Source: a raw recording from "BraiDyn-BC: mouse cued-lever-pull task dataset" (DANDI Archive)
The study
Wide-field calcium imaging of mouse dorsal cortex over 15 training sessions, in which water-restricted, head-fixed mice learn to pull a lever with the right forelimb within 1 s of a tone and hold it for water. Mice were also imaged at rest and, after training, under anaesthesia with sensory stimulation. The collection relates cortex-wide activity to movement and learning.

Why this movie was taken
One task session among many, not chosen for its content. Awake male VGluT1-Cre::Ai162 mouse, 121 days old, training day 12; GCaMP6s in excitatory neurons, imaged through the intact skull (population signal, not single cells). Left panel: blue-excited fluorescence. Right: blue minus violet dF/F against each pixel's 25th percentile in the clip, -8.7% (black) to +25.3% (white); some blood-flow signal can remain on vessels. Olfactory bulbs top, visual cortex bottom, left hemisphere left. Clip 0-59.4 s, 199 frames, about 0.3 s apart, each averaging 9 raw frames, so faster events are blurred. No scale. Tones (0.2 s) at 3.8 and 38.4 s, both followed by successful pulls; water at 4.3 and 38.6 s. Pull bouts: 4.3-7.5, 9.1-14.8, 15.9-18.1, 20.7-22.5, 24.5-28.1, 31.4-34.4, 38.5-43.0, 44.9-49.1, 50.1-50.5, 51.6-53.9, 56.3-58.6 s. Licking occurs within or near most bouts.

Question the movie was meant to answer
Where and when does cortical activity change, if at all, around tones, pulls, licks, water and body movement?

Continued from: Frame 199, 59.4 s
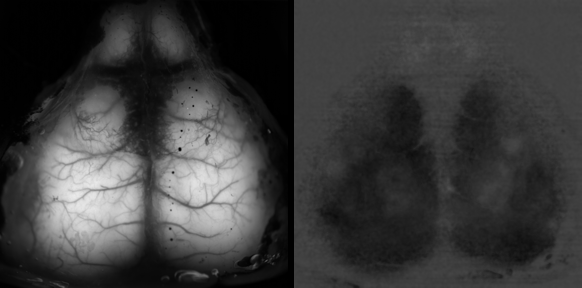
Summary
The dorsal cortex of this awake mouse moves between large-scale network states as excitatory firing changes, with GCaMP6s reporting summed population calcium. It began with a right sensorimotor focus (0.0 s) and was already quiet by 1.2 s, before any tone. Both cued trials reached near-global activation (4.2 and 38.7 s), but frontal and probably whisker cortex were already up while limb areas stayed low (3.6-3.9, 38.4 s), as before several uncued pulls (20.4, 24.3, 30.9-31.2, 55.8-56.1 s). Limb areas then joined around pull onset, frontal activity faded, and paired limb-trunk areas sustained the movement state (for example 21.3-22.5 and 46.2-48.0 s), probably through motor output, posture and proprioception. Far-lateral, probably mouth-face, foci rose with every bout of lick contacts (25.8, 33.0, 48.9 s). Anterolateral strips behaved differently, often building after licking stopped and outlasting it (6.9-7.8, 43.5, 53.7-54.6 s). Most bouts gave way to deep lows (24.0, 35.4 s), probably reflecting withdrawn excitation, with delayed blood absorption possibly adding. Visual cortex and the olfactory bulbs followed partly separate courses.

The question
The movie answers partly. Activity clearly changes around pulls: frontal cortex often rises first, by about 0.2-0.7 s (31.2 s), bilateral limb cortex dominates during pulling (48.0 s), and widespread lows follow most bouts (18.9 s). These links are not strict. Frontal rises at 2.7 and 37.2 s led to no immediate pull, bouts at 9.1, 15.9, 50.1 and 51.6 s lacked a clear frontal lead, and the last shutdown began before release (58.2 s). Licking adds far-lateral activity within about 0.3 s. Body movement, known only as 2 s averages, covaries with limb and face cortex (r about 0.8), though in a resting clip of the same mouse broad activity occurred with little movement. Pre-pull activity fits other work in which cortical signals predicted self-initiated lever pulls seconds ahead (PMC9671502). Tone and water effects cannot be isolated, because only two trials occurred and cue, pull, licking and reward nearly coincided (4.2-4.8, 38.4-38.7 s).

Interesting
Presumed barrel cortex repeatedly falls to within a few percent of reference inside limb cortex at 10-25%, often lower or earlier on the left (45.6-48.0 s), and stands above limb cortex at 55.2 s. This could mean that whisker and limb networks alternate. I am confident of the pattern but not its cause; whisker video, area mapping and interneuron imaging would test inhibition against reduced input, and better blood correction would test artefact.

The anterolateral strips are active without lick contacts (7.8, 47.4, 54.0 s), so they are not a simple licking signal. Swallowing, jaw or combined mouth-forelimb control could drive them. Confidence is moderate; jaw video or muscle recording would test it.

The bulbs often lag cortex at uncued pulls and peak late, yet fall while limb cortex stays active (48.0 s). Sniffing or feedback to the bulb could drive them separately. Confidence is moderate; record respiration and silence feedback axons.

Right limb cortex, ipsilateral to the pulling limb, is often stronger early (21.3, 39.6, 45.6 s), with left hindlimb-trunk cortex dominant later in some bouts (27.6, 41.4 s). Bracing with the left forelimb and later postural shifts could explain this. Confidence is low, as the left side came up first at 9.0, 24.6 and 45.0 s; paw-force sensors and left-lever training would test it.

